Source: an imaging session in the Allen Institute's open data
# Each picture sets its own level of inhibitory activity in a mouse's visual cortex

Over tens of seconds, the inhibitory neurons of this mouse's primary visual cortex swelled and subsided together. Swings like these are usually put down to arousal. Here, within a stretch of running, about two-fifths of the swing followed something simpler: which of eight photographs was being flashed on the screen. Four-fifths of the cells were more active under one photograph than under the three lowest, even during the blank gaps between flashes. Exchanging the highest for the lowest moved the population about as far as stopping running did.

The mouse was supposed to report these exchanges by licking, and it almost never did. It ran, rested and ran again, and so revealed how the circuit treats the same pictures in two very different states.

## The circuit and the experiment

Cortical inhibition comes from several families of neurons. Parvalbumin cells restrain the cell bodies of excitatory neurons, and somatostatin cells restrain their dendrites. VIP cells mainly inhibit somatostatin cells, which inhibit them in return. Layer 1 holds further types that act on the uppermost dendrites. Because these families also silence each other, a stimulus can lower the activity of many inhibitory cells by exciting a few.

In this adult male mouse, the calcium indicator jGCaMP8s was targeted to all inhibitory families, without telling them apart. The microscope followed 603 cell bodies for an hour, about 9.5 times a second. They lay in eight planes, 400 µm wide, from 38 to 328 µm deep, roughly from layer 1 to the bottom of layer 2/3. No cell appeared to be counted in two planes.

A photograph appeared for 250 ms, followed by 500 ms of grey. It repeated for a series lasting typically 9 s, and then another took its place. Licking just after a change earned water. The mouse, head-fixed on a wheel, was still in training and earned only 19 of 322 possible rewards. It ran almost without pause for 27 minutes and later took two long rests, of about four and nine minutes, each followed by more running.

Activity below is fluorescence above or below each cell's average for the hour, as a percentage of that average, with the glow of surrounding fibres subtracted. Differences are given in percentage points. Pictures carry their numbers from the Allen Institute's set, which is matched for overall brightness. Neither the pictures themselves nor pupil and eye measurements were available.

## The picture sets a shared level

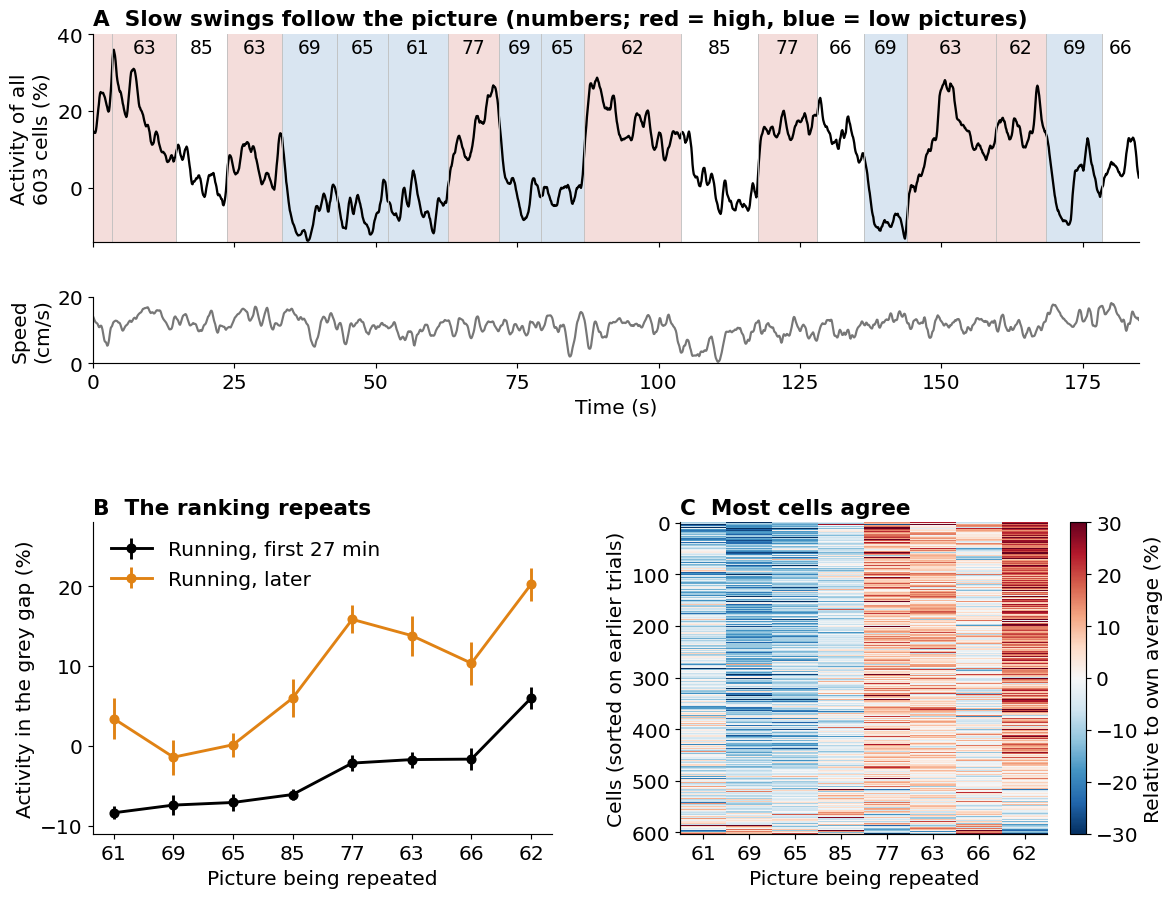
**Most cells rank the pictures alike.** While the mouse ran, activity in the grey gaps stood 17 points higher under picture 62 than under picture 69; panel A shows an especially clear stretch. For comparison, an average repeated flash raised the population by 2.8 points, and running in the second half of the hour raised it by 16 points over rest. Pictures 62, 77 and 63 were the high pictures, with 66 close behind, and 61, 65 and 69 the low ones.

The ranking held across the hour (panel B), with a correlation of 0.91 between the first long run and later running. The whole first run, however, sat about 10 points lower for unknown reasons, only 5 above the later rests. Within those two periods, picture identity predicted 44% and 41% of the variation between series, tested on series left out of the prediction. Shuffled picture labels never exceeded about 9%. Running speed accounted for 3% and 9%. More than half of the variation remains unexplained, and arousal may well supply some of it.

Of the 603 cells, 480 were reliably more active under picture 62 than under the low pictures, and 363 were at their most active under it (panel C). The effect was 18 to 20 points in every plane down to 200 µm. It measured 7 points at 328 µm, but that decline depends largely on subtracting the surrounding glow and may not be real. The effect itself was not merely glow, because cell bodies brightened about twice as much as their surroundings. Focus drifted by no more than 3 µm.

Nor did the high pictures simply imitate running. How much a cell gained from them said almost nothing about how much it gained from running (correlation 0.09), although each gain was repeatable by itself (0.79 and 0.85). Picture and locomotion therefore seem to reach the network by different routes, though the pictures could act partly through the pupil or arousal. The likeliest source of the agreement among cells is shared input. All lie under one small patch of the visual field, and many presumably pool the same excitatory neighbours. Another patch of cortex might rank the pictures quite differently.

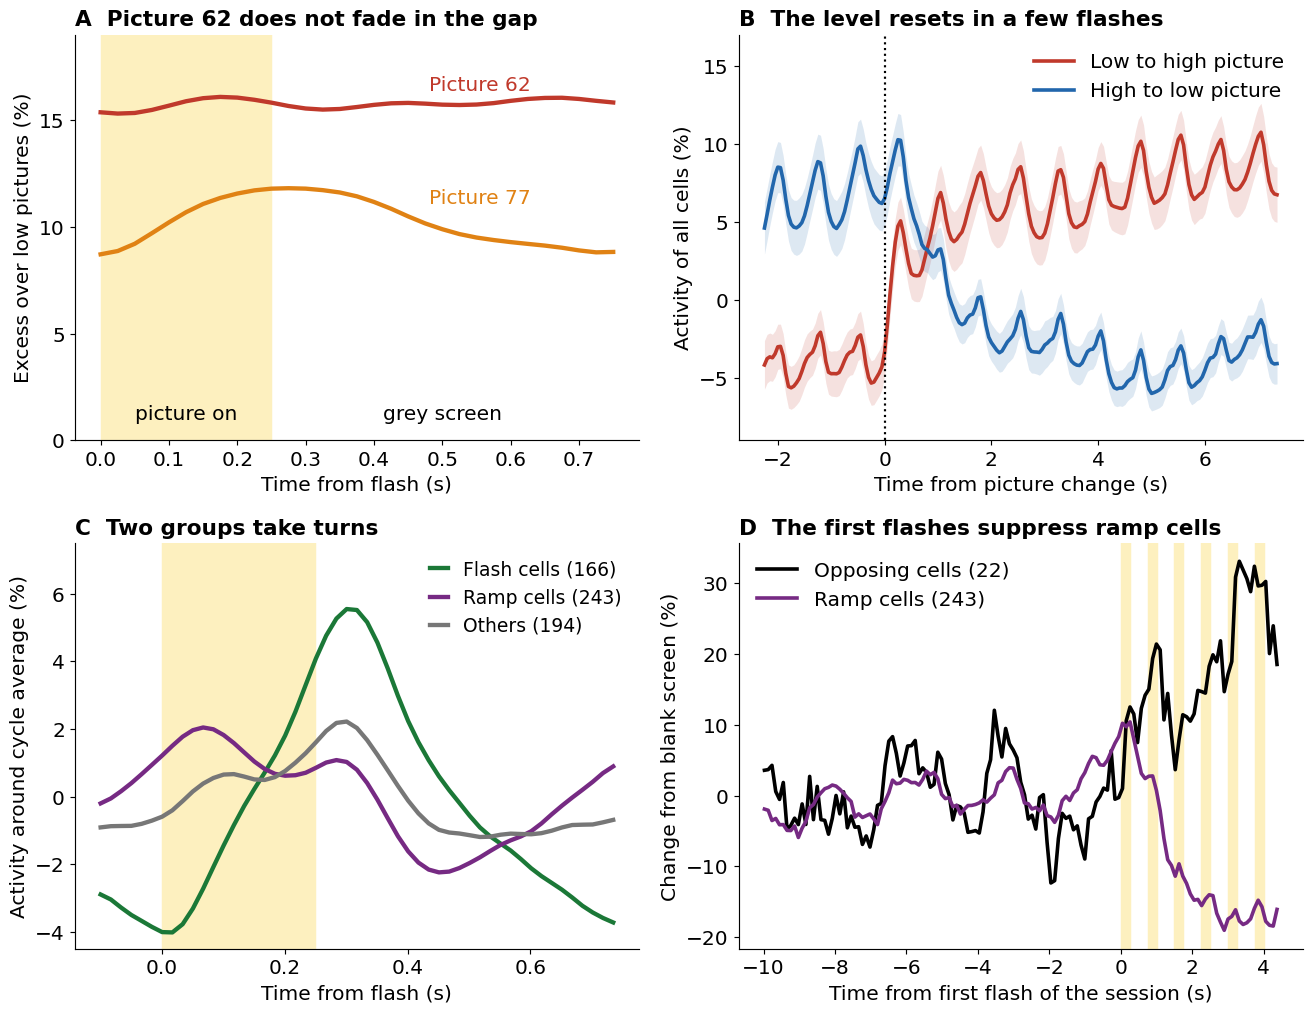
**Under one picture, the raised level does not fade between flashes.** Calcium clears slowly, so a strong response to each flash could pile up and mimic steady firing. That would leave a sawtooth, and pictures 77, 63 and 66 did produce one. The excess of picture 77 over the low pictures fell from 11.7 to 8.8 points during the gap (panel A). Picture 62 behaved differently, with an excess of 15.5 points early in the gap and 15.9 at the end. Its flashes were not even especially effective, evoking 2.2 points against 4.8 for picture 77. While the screen is blank, the cells probably keep firing faster after picture 62 than after a low picture.

The level is not a long memory. After a change, it rose with a time constant of roughly 0.8 s and fell with one of roughly 1.5 s (panel B). Slow calcium clearance contributes to both figures. The level thus reflects the last two or three flashes, which is enough to bridge a gap. During the later running, the pattern across cells in the gap identified the picture 98% of the time, against 12.5% by chance, though lingering calcium helps here too.

Firing that carries stimulus identity for several hundred milliseconds is known from cat visual cortex (Nikolić et al., 2009, PLoS Biology). Here, such an after-effect appears to be shared by most of the local inhibitory population, and it may be lingering suppression by the low pictures as much as excitation by picture 62. It could arise within the cortex or be inherited from adaptation in the retina or thalamus.

## Cells that take turns

**Some cells answer the flash, and others climb during the gap.** During running, 166 cells (28%) rose with the picture and fell in the grey. Call them flash cells. Another 243 (40%), the ramp cells, climbed through the grey (panel C of the figure above). The two groups are the ends of a continuum, and in the first run alone they were about equally large. A cell's tendency was nevertheless stable. Of the cells assigned to either group during the first run, 99% moved in the same direction later.

Flash cells peaked about 300 ms after picture onset at every depth, but the deep ones rose sooner. Those at 237 to 328 µm reached half their peak at a median of 150 ms, and those at 38 to 158 µm at about 200 ms. That lag is too long for excitation simply passing up a synapse or two from the input layer. Cell types with different inputs or calcium kinetics are a likelier cause.

Ramp cells peaked about 70 ms after onset, showed a smaller bump at 300 ms, reached their low point at 450 ms, and then regained 2.5 points before the next flash. They climbed whether the mouse was speeding up or slowing down. They also carried most of the effect of picture 62, gaining 21 points where flash cells gained 8.

The two ends of the session suggest what the ramp is. When flashes of a low picture first replaced the blank screen, 91% of ramp cells dimmed within a few seconds, and the median fall was 16% (panel D). Running speed barely changed. When the flashes finally stopped, after the high picture 77, ramp cells did not rebound. Over 20 s of blank screen, however, they averaged 14 points above their recent level under the low pictures. Each is a single event, but together they suggest that the low pictures, at least, suppress ramp cells, which partly recover between flashes. VIP cells are known to ramp between familiar pictures in this task (Garrett et al., 2020, eLife). A group comprising 40% of the recorded cells, found at every depth, probably includes other families as well. No flash was ever omitted, so recovery cannot be separated from anticipation.

**A few cells move against the crowd.** Twenty-two cells, under 4% of the population, were reliably less active under picture 62 than under the low pictures, by a median of 16 points. The count is approximate, since only seven dimmed reliably before the brightening glow around them was subtracted. Nineteen of the 22 were flash cells, and 17 lay at 200 µm or deeper. When the first flashes of the session pushed the ramp cells down, these opposing cells rose by a median of 20% (panel D). They opposed the majority chiefly over picture 62, and picture 66 raised both groups. So did running, which lifted the opposing cells by 25 points.

Somatostatin and VIP cells are known to have complementary tastes, for strong and weak contrast respectively (Millman et al., 2020, eLife). My guess is that the opposing cells are somatostatin cells, and that picture 62 presents something weak or fine-grained to this patch of cortex. It would then fail to recruit them, leaving their many inhibitory targets free to fire. On this view, the highest picture is the one that suppresses least. In support, the cells that dimmed most when the flashes began tended to gain most under picture 62 (correlation 0.45). The session shows the opposition, but no connection between the cells.

## At rest, flash responses fade but the picture still counts

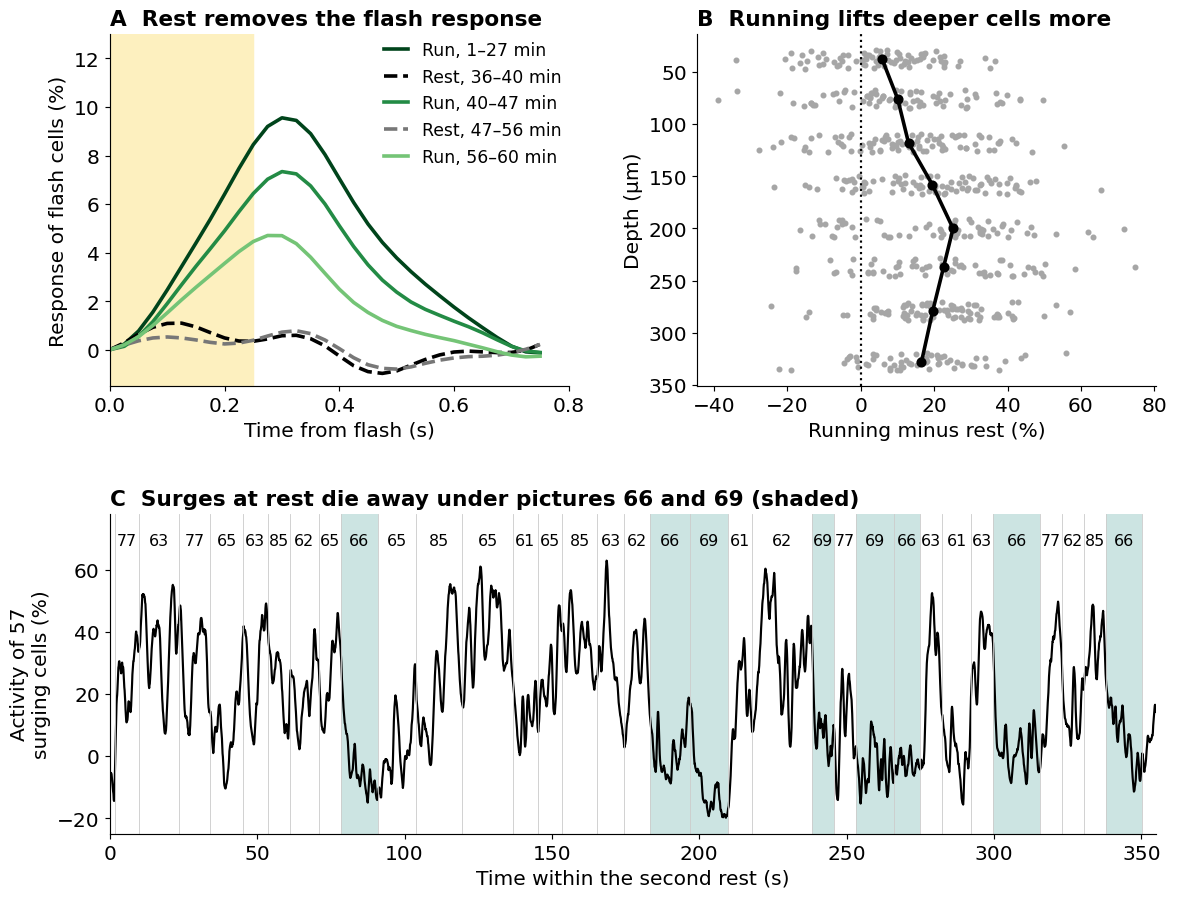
**Flash cells all but stop following the flashes.** Their response, averaged from 150 to 350 ms, was 6.5 points in the first run, 0.8 in the first rest, 4.9 on running again, 0.9 in the second rest and 3.6 in the last run (panel A). The response declined over the hour, but that decline cannot explain two collapses and two recoveries. What remained at rest was a pair of small bumps, after the picture appeared and after it vanished. Flash cells lost their timing more than their activity: their average level fell by 7 points, while that of ramp cells fell by 23.

The picture still set the level. Picture 62 stood 11 points above the low pictures, against 15 during running, and largely the same cells carried the difference (correlation 0.65). The pattern in the gaps, however, identified the picture only 38% of the time.

Compared with rest, the later running lifted cells in the top two planes by a median of 8 points and cells at 200 µm or deeper by 20 (panel B). The first run showed no such clear gradient. About 400 cells were consistently more than 5 points higher during the later running, and only a few dozen were that much higher at rest. Cells that preferred rest were about three times as common in the top two planes as in the deep ones.

Other work shows that locomotion strengthens the visual responses of interneurons, and that its effect on their baseline varies with depth (Dipoppa et al., 2018, Neuron). Preference for quiet or aroused states also follows molecular subtype (Bugeon et al., 2022, Nature). A changing mixture of types could therefore explain the gradient. The collapse of the flash response probably reflects withdrawal of the modulatory drive that accompanies running. Drooping eyelids or a shift of gaze could contribute, and neither can be excluded.

**The resting circuit surges under some pictures and not under others.** With the wheel motionless, a group of 57 cells, 39 of them flash cells, repeatedly rose together by about 43 points (panel C). The other cells rose by 10 on average, and the surrounding tissue by 9. There were 34 such surges, lasting a median of 4.6 s. They occurred in both rests, but three-quarters fell in the last six minutes of the second, the stretch shown. They filled 24% of the still time, against 5% of the later running time. During a surge, the population generally followed individual flashes even less than in the rest of the still period.

The surges looked spontaneous, yet they depended on the screen. From the third flash of a series onward, they occurred in none of 22 series of pictures 66 and 69, and in 27 of 48 series of the other six, although rarely under picture 61. Shuffled labels gave so strong a dependence on picture at most about once in a hundred tries. Much of this is the ranking that the same cells followed during running (correlation 0.6), with two clear exceptions. Picture 65, a low picture during running, allowed surges in about half its series, while picture 66, fairly high during running, allowed none.

The surges thus look like an unsteady form of the level that the picture sets. One possibility is that the resting network sits near a threshold for self-sustaining activity, and that some pictures recruit enough inhibition to keep it below. This is a guess based on about twelve minutes of stillness. The surges could also be the calcium trace of a rhythm too fast for the microscope to resolve.

## Changes register even when the mouse does not lick

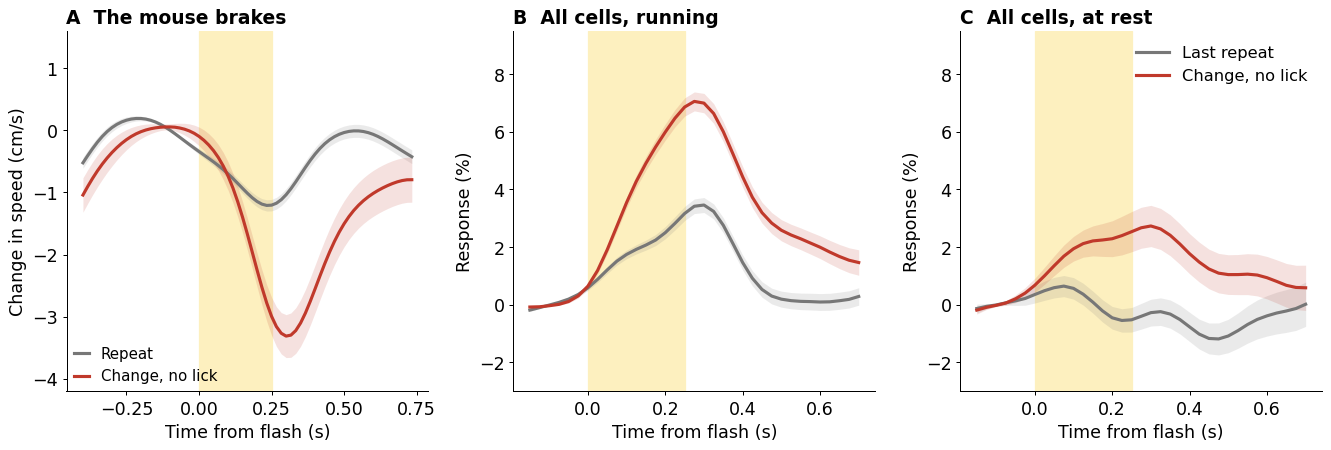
**Both the cells and the legs respond to missed changes.** Across 222 changes that the running mouse let pass without a lick, the population response rose from 2.8 points on the last repeat to 6.2 on the new picture (panel B). The response was reliably larger in 272 cells (45%) and reliably smaller in none. The enhancement reached 69% of flash cells and 30% of ramp cells, and it was largely gone by the next flash. It added to the shift in level, measuring 3.5 points between pictures of similar level, 6 on a step up and nothing on a step down. On single flashes, the population distinguished a change from a repeat 76% of the time.

The running mouse also braked (panel A). It slowed by 2.8 cm/s after an unanswered change and by 0.8 cm/s after a repeat. During a 17-minute stretch without a single lick, the figures were 3.3 and 0.7 cm/s. Many of its misses were therefore failures to lick at something that had already affected its movement. The braking weakened with time and was no longer reliable in the last 20 minutes.

Braking is unlikely to have caused the neural signal. That signal reached half its size at about 100 ms, and the braking at about 220 ms. It was just as large on changes without extra braking, at 3.3 points against 3.4. It also survived at rest, when the response to repeats had all but vanished (panel C). A change then added 2 to 3 points, but with only about 60 resting changes, the true increment could be anything from a third of the running one to all of it.

The probable mechanism is adaptation specific to each picture: repetition weakens one set of excitatory inputs, and a new picture arrives through fresh ones. Such fresh input may be strong enough to get through even at rest. The 19 rewarded changes are too few to show whether this signal guides licking.

## What this session adds

In this patch of cortex, inhibitory neurons had no single baseline on which visual responses rode. Their level between flashes differed about as much between the highest and lowest pictures as between a rest and the running around it, and the two influences were distributed differently over the cells. Flash cells followed repeated pictures mainly when the mouse ran, while the identity of the picture, and a change of picture, got through in either state.

All of this comes from one hour in one poorly performing mouse, so it cannot show what learning contributed. More activity in inhibitory cells also need not mean more inhibition of excitatory cells, which were not recorded. The clearest test of the proposed mechanism would be to identify the opposing cells and silence them. If they hold the rest of the network down, the low pictures should then come to resemble picture 62.

